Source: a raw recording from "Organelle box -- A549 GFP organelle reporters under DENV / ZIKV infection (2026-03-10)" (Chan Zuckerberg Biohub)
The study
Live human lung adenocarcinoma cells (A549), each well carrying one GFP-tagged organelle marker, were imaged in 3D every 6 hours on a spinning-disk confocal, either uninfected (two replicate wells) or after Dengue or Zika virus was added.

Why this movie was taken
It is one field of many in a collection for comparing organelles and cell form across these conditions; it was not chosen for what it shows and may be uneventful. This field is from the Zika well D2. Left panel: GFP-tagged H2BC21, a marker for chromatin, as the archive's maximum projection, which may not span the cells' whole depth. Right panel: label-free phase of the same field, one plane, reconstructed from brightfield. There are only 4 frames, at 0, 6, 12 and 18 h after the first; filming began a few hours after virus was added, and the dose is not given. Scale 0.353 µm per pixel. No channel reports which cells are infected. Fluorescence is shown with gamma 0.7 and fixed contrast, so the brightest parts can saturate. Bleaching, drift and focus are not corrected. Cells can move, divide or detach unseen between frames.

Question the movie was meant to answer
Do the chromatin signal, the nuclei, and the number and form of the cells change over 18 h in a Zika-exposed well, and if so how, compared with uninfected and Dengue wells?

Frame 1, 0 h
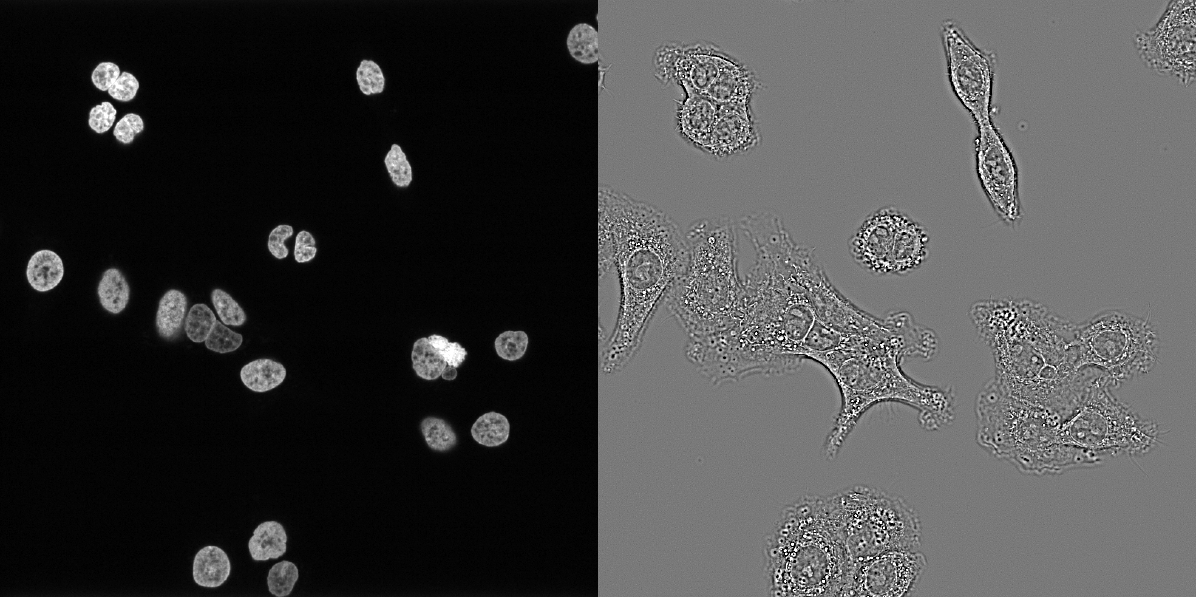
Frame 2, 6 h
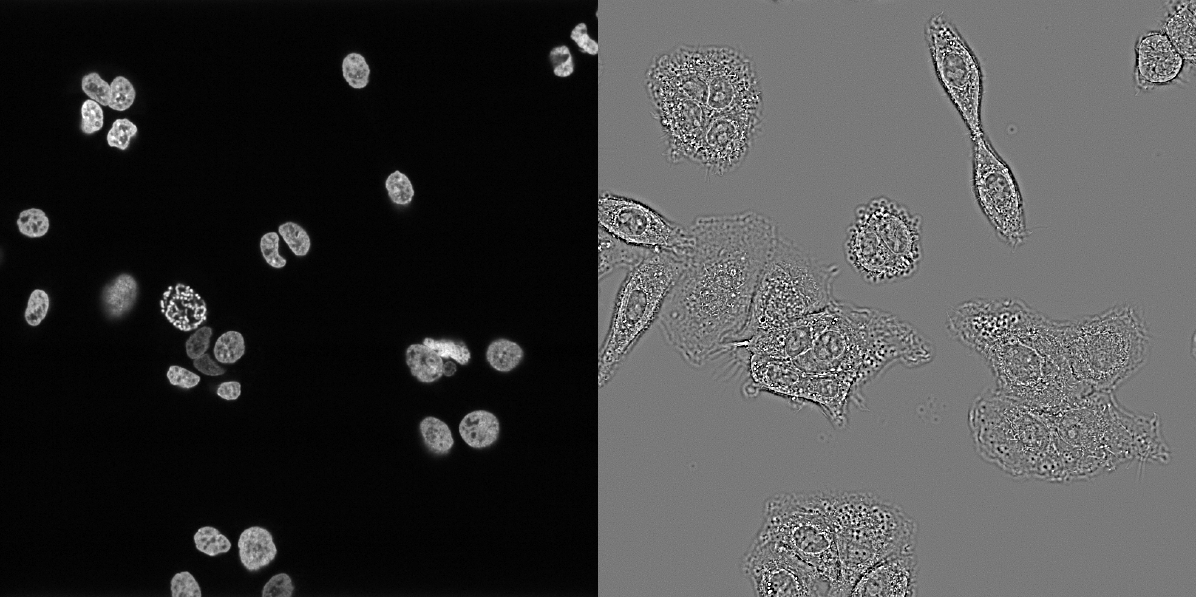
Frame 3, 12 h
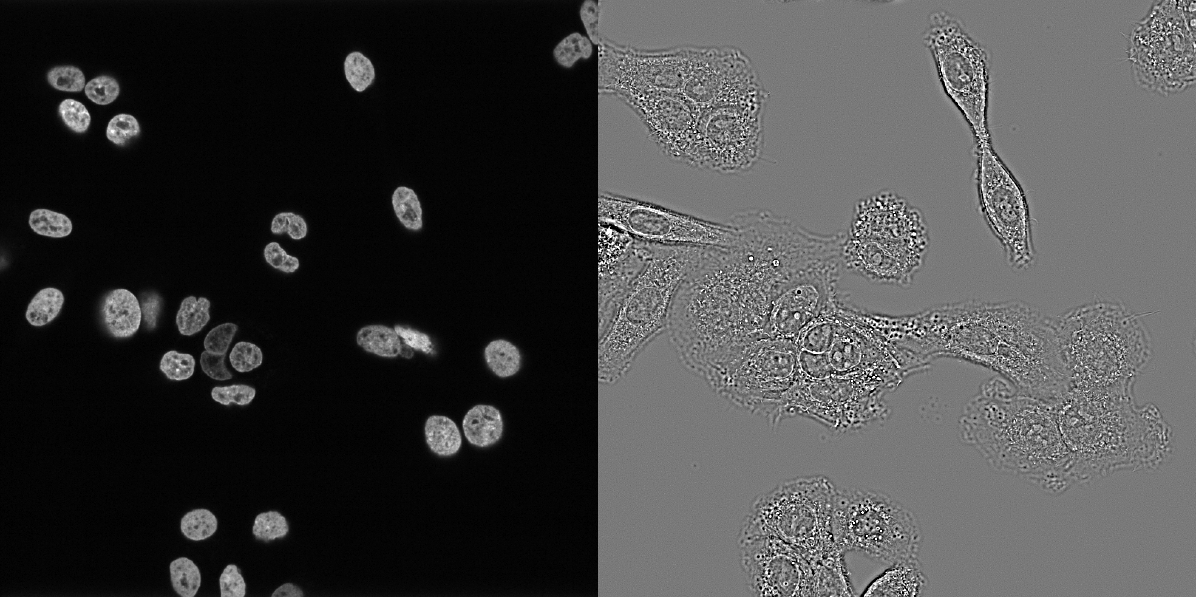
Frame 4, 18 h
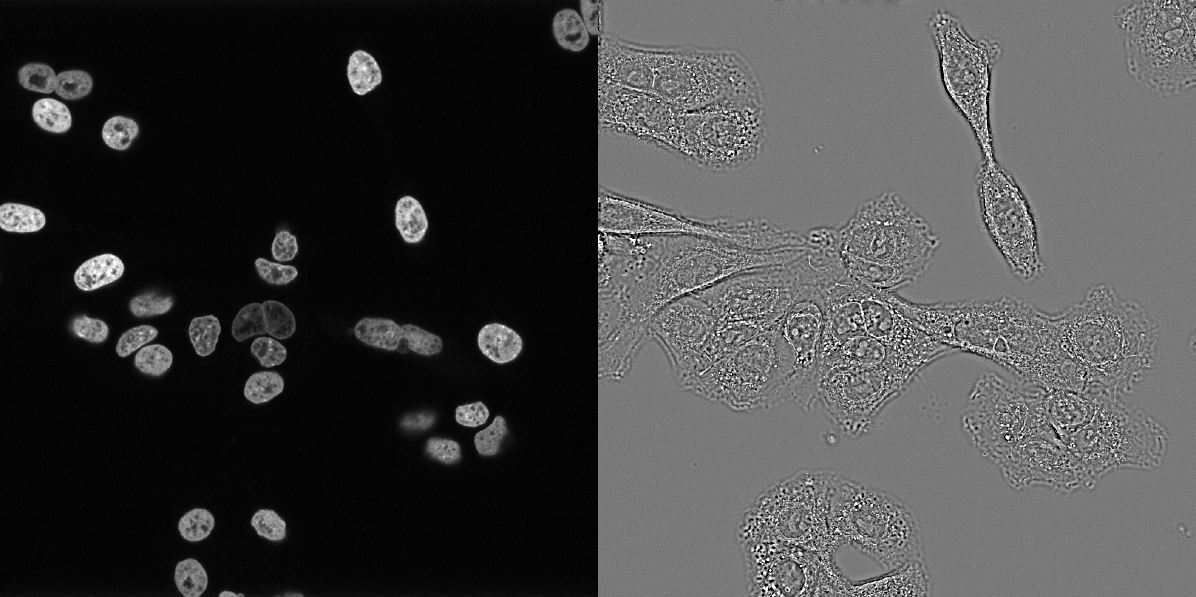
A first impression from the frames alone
A very bright, compact chromatin body slowly loosens until it looks like an ordinary second nucleus. Seen: at 0 h a lobed, saturated H2B body abuts a paler nucleus. It loses most of its saturation by 6 h, is smoother and elongated by 12 h, and at 18 h matches its neighbour in brightness and has nucleolus-like gaps. Known: apoptotic chromatin normally fragments or is cleared, and mitotic chromatin decondenses within about an hour or two. Inference: one nucleus of a multinucleate cell was abnormally compacted and slowly recovered, so two nuclei in one cytoplasm may have been in different chromatin states. Engulfed chromatin losing H2B, or replacement between frames, is less likely but open. Nothing ties it to Zika.

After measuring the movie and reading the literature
Compact bright nucleus dims over 18 hours
In one nuclear group of a Zika-exposed well, a small, bright, lobed nucleus beside a paler nucleus and a micronucleus-like body dimmed over 18 hours until it matched its neighbour; two ordinary nuclei in the same field dimmed almost as much, so slow chromatin loosening is possible but unproven, and nothing links it to the virus.

Three things the interpretation needs could not be tested: volume and total H2B in 3D, a membrane around or between the nuclei, and what happened before 0 h. What follows concerns one event, seen in one of six movies.

At 0 h a nuclear group in the right-hand island holds a pale nucleus with nucleolar gaps, a lobed, partly saturated body against it, and a small dim micronucleus-like body at their junction. The small body stays there in all four frames, with a phase outline at 0, 12 and 18 h, so replacement of the bright body is unlikely.

The change is real. The body's linearised mean is at least 0.78, then 0.59, 0.51 and 0.24; its neighbour goes 0.38, 0.35, 0.28, 0.23. The ratio falls from at least 2.05 to 1.02, but not smoothly: it does not fall between 6 and 12 h. Smoothness at the start is not only saturation. When the other nuclei were scaled to the body's brightness and clipped, none of 20 was as smooth at 0 h, but 11 of 23 were at 18 h.

What it means is less certain. Two of nine tracked ordinary nuclei fell to 0.39 and 0.40 of their starting brightness while growing, against at most 0.31 for the body, and they fell faster by 6 h. Dimming is therefore no proof of decompaction, and the body may be an extreme of small bright nuclei diluting their label. The lobed, smooth start is the better evidence for compaction. Against it, its area shrinks from 83 to 73 µm² between 6 and 12 h.

Could the projection have made this? In part. A maximum projection cannot separate concentration, thickness and amount, and a stacked nucleus flattening as the cell stretches would contribute; depth effects are visible in a Dengue field. The early fall at constant area argues against geometry alone. Two telophase masses there were more saturated and were faint by 6 h, so normal mitotic exit fits poorly.

None of five other movies gave a clear match, but the scan cannot exclude one. An uninfected lobed nucleus also dimmed, 0.79 to 0.57. Nothing ties the event to Zika.

The record reports no results. The nearest paper opened, PMC5638862, shows condensed nuclei relaxing over about 7 h after MCPH1 depletion and CDK1 inhibition; unequal condensation in multinucleate cells is known (PMC6721583). I put a slowly relaxing compact nucleus at about 40%, and an ordinary bright nucleus losing or diluting label at about 35%. The raw z-stack would decide between them.

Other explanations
1. Ordinary small bright nucleus, in the same or an overlying separate cell, diluting or losing H2B-GFP as it grows (about 35%). For: two upper-left nuclei began small and bright (90 and 83 µm², 0.63 and 0.58) and fell to 0.39-0.40 while growing; the body's area is similar; adjacent contrasts above 2 occur in 21 of 257 segmented pair-observations across six movies, an upper figure inflated by segmentation errors. Against: the body was brighter, lobed and smoother (0 of 20 others as smooth at 0 h). No border is seen between the nuclei in phase, but phase is one plane and cannot exclude one.
2. Geometry or projection: a folded, stacked or on-edge nucleus flattening (about 12%). For: area grows at 18 h as the cell stretches; depth effects occur here (Dengue_5 daughters faint and blurred at 6 h). Against: brightness falls by 6 h with area unchanged.
3. Fusion with label equalising (about 4%). Against: the pale nucleus falls, 0.378 to 0.233.
4. Engulfed or pyknotic chromatin losing H2B (about 5%). Against: it ends with ordinary nuclear texture and outline, without fragmenting.
5. Replacement between frames (about 2%). Against: landmark in 4 of 4 frames, intermediates at 6 and 12 h.
6. Normal mitotic exit at 0 h (about 2%). Against: two telophase masses measured in Dengue_5 had 0.53-0.58 of pixels saturated and were faint (partly out of depth) at 6 h, against 0.21 here and still bright at 12 h.
7. Bleaching, drift or saturation alone: not sufficient, given the neighbour ratio and a check.
A Zika effect is untestable: one event, one well, no infection channel.

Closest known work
Nearest, PMC5638862 (opened at search terms): live HeLa H2B-Red cells depleted of MCPH1 carry condensed chromatin within an intact nuclear envelope and, after CDK1 inhibition, take 409 ± 142 min to decondense, slowly and progressively. Same: hours-long relaxation of a condensed nucleus. Differs: depletion and drug, not one nucleus beside an uncondensed one. Left as new, if decompaction were proved: a single nucleus of a probable multinucleate, undepleted cell doing this over 12-18 h.
PMC6721583 (opened at terms): asynchronous multinucleate and micronucleated cells with premature condensation. Same: unequal chromatin states in one cytoplasm. Differs: chromosome preparations, no recovery followed.
PMC7502055 (opened at terms): HeLa-H2B-GFP micronuclei mostly persist; nuclear shrinking with brightening is scored as death. Recovery is not described in the passages read.
PMC2903487 (opened at terms): chromosome volume changes only incrementally after the first hour of G1; about 40% of H2B turns over with a half-time near 2 h, a route for label loss.
PMC5180086 (abstract only): Zika and mitotic abnormalities in neural progenitors. PMC5303270 (opened, no passage matched): Zika, centriolar foci and spindle positioning. Neither abstract reports such a nucleus.

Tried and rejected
Automatic watershed merged body and neighbour at 0-12 h, so outlines were hand-drawn and checked by Otsu. The bright-nucleus scan found mitotic chromatin and a bright uninfected nucleus but missed this body, so it cannot show rarity. Small-disc tracking misplaced one nucleus at 18 h and was replaced by whole-nucleus tracking. My first statement that ordinary nuclei dimmed at least as much as the body was too strong: 0.39-0.40 against at most 0.31. Clipping as the sole source of smoothness was tested and rejected. Projected sums were not taken as DNA or H2B content. ZIKV_12's condensed round nucleus was rejected as a repeat: it does not relax. A last literature search was refused, quota used.

